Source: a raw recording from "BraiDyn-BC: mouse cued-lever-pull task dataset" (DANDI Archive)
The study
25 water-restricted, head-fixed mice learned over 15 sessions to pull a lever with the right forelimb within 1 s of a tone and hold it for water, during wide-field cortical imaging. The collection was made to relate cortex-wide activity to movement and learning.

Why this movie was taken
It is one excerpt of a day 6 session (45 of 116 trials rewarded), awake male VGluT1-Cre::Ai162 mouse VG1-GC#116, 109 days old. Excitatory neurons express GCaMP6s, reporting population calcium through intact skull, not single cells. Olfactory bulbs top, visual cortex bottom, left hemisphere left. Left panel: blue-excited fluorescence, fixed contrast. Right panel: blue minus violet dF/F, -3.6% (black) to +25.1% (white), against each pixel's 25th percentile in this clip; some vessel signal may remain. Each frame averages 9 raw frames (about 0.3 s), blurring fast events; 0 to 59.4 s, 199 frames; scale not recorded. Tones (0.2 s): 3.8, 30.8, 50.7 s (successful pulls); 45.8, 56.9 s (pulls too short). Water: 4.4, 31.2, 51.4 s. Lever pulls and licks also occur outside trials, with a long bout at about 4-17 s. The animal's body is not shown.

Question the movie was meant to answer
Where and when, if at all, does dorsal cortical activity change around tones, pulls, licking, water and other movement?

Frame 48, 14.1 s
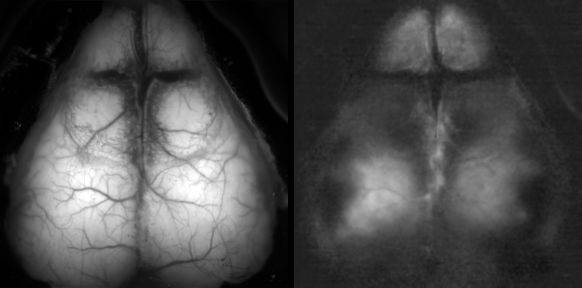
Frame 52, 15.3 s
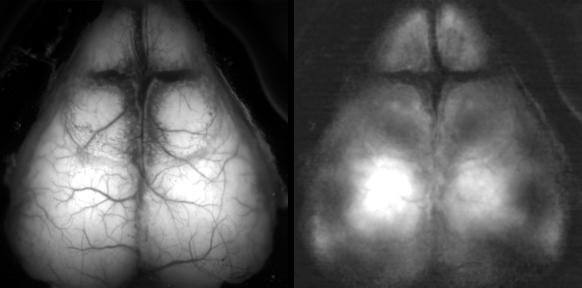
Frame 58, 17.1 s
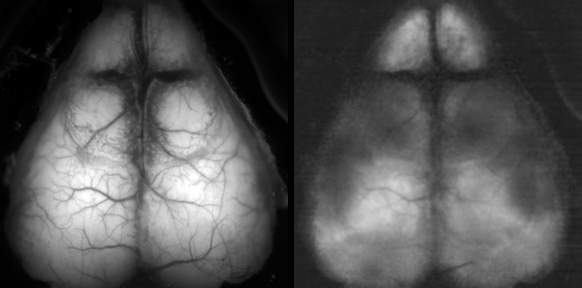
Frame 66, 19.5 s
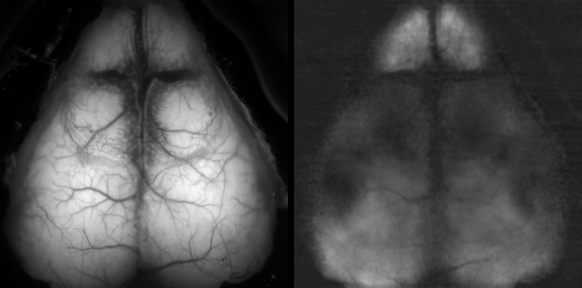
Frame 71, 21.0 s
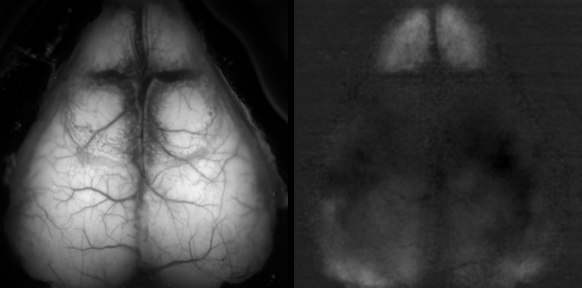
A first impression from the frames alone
The same small lateral sites flip sign: below baseline during or after pulling, lit when the mouse is still. The dark lateral pockets at 8.4-13.5 s and 18.6 s (pulling), and on the right at 35.4 and 48.6 s (after pulling), appear by eye to lie where bright foci appear at 21.9 and 37.2 s (lever still, central cortex dark), and on the right at 28.8 s and before the lever moves at 57.3 s. The notes treat pockets and foci separately. If it is one site, it has its own polarity relative to the central territory, rather than being a weaker part of the movement response. Inference: movement could gate or suppress this field, whisking could occur mainly in stillness, or limb cortex could inhibit it laterally. Movement usually raises activity across much of mouse cortex, so a consistent local inversion is worth testing. Nearby lateral vessels could make a delayed blood dip, and the baseline is clip-relative.

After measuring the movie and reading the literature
Side cortex patch goes quiet during sustained pulling
In one mouse, a small patch on each side of the cortex loses activity once lever pulling is under way while its neighbour stays active, but it does not reliably drop below its resting level, and its response at pull start was opposite on the two days examined.

Tests that failed or could not be run come first. The claim needs the site to fall below rest when the mouse pulls. In the main movie it does not: it rises at 8 of 9 (left) and 7 of 9 (right) pull starts and averages higher in pulls than in stillness. In four longer bouts it fades every time, but only 1 of 4 (left) and 3 of 4 (right) end under the still mean. Whisker video and session averages were not available, so the cause is untested.

Is it one site? The chosen pocket and focus frames give near mirror-image local maps (r -0.86, -0.83), better than random still frames (p 0.032, 0.005). Once central activity is regressed out this drops to -0.27 and -0.29. The match is therefore largely set by the neighbour's edge, and the frames were pre-selected. The 57.3 s focus is elsewhere. Contrast with the surround does reverse (p 0.006, 0.018), more weakly outside the first 20 s.

Day 1 of the same mouse gives the best evidence for real independence. At pull onset the site falls in 11 of 11 (left) and 9 of 11 (right) bouts while central cortex rises in 11 of 11, and blue light alone shows the fall. Yet it falls from a raised pre-pull level to about rest, not reliably below it. This is opposite to the day 6 onset response, and three other mice show mean rises. So the finding concerns one mouse, and the onset sign differs between its two recordings.

The best account is a lateral somatosensory site that is active before or at pull start and returns to rest while the limb-related centre (inferred) stays on. Whisking that stops as pulling proceeds would fit: the day 1 drop lies near, though posterolateral to, the whisker-evoked centre, and a frontal pair dips weakly. But the whole whisker-evoked field falls only slightly on day 1 and rises on day 6. Active inhibition is possible, about 12%.

Could processing produce it? The 25th-percentile zero makes resting cortex look dark, 0.3 s averaging blurs onset order, and one-minute excerpts give few bouts. Violet subtraction alone creates the slight sub-zero level on the right at 8-14 s. These explain the apparent "below baseline", but not the day 1 blue-only fall.

The nearest opened paper, PMC8285666, reports orofacial deactivation beside activated cortex after a whisker cue. What may be new is a lateral fall at lever-pull onset, on one day in one mouse. The source paper's passages do not describe it.

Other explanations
1) Active suppression or lateral inhibition during pulling (about 12%). For: day 1 onset fall 11/11 and 9/11 as the central site rises; late-bout trend below still -1.08/-1.45% (p 0.14/0.07). Against: level reached is not reliably below still; day 6 rises instead; 0 of 4 other movies has pull mean below still.
2) Pure contrast illusion, no independent site behaviour (about 15%). For: regressed co-localisation only -0.27/-0.29 and regressed pull effect null on day 6. Against: day 1 opposite-signed change.
3) Blood residue as main cause (about 8%). For: right sub-zero level at 8-14 s comes from subtraction; violet also changes at day 1 onset (about -1%). Against: blue alone shows rise, fade and fall.
4) Prior-bout carryover: on day 1 bouts are frequent and pre-pull windows can contain licking or earlier pulls, so raised pre-pull level may not be true anticipation; not separated.
5) Clip-relative baseline: explains why black is not inhibition; does not change pull-vs-still comparisons.
6) Different sites: upheld for the 57.3 s focus.

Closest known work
Nearest: PMC8285666 (opened, passages): wide-field imaging shows orofacial sensorimotor cortex briefly deactivated beside activated areas. Same: neighbouring fields change in opposite directions. Differs: sensory-triggered, orofacial, learned lick withholding. Left as new: a bilateral lateral somatosensory site falling at lever-pull onset, on one day in one mouse.
PMC12307678 (opened, passages): same dataset; area-specific return to baseline after pulls, not this site.
PMC10263341 (opened, passages): barrel excitatory cells depolarise at whisking onset without a significant sustained firing-rate rise; single cells, no pulling.
PMC7332290 (opened, passages): barrel cortex less tightly tied to body movement in a lick task; no pocket.
PMC7142160 (search abstract only): association areas suppressed early in texture trials.

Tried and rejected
Central-regressed tests on day 6: co-localisation weak, pull effect null. Whole whisker-evoked field: rises with pulls on day 6 (+5.3/+3.8%), so the pocket is not the whole field. Load sensor: site r -0.03/0.06, central 0.68/0.73. Lag analysis inconsistent. My earlier statement that the site brightens at pull starts is withdrawn for this mouse in general: day 1 shows 0/11 and 2/11 rises. Whisker maps needed mirror subtraction because global waves under anaesthesia swamped them. Many tests were run on few bouts without multiple-comparison correction. Not run: session-wide trial averages, whisker video (not in the movies). Nine literature searches were run; those results listed no match.

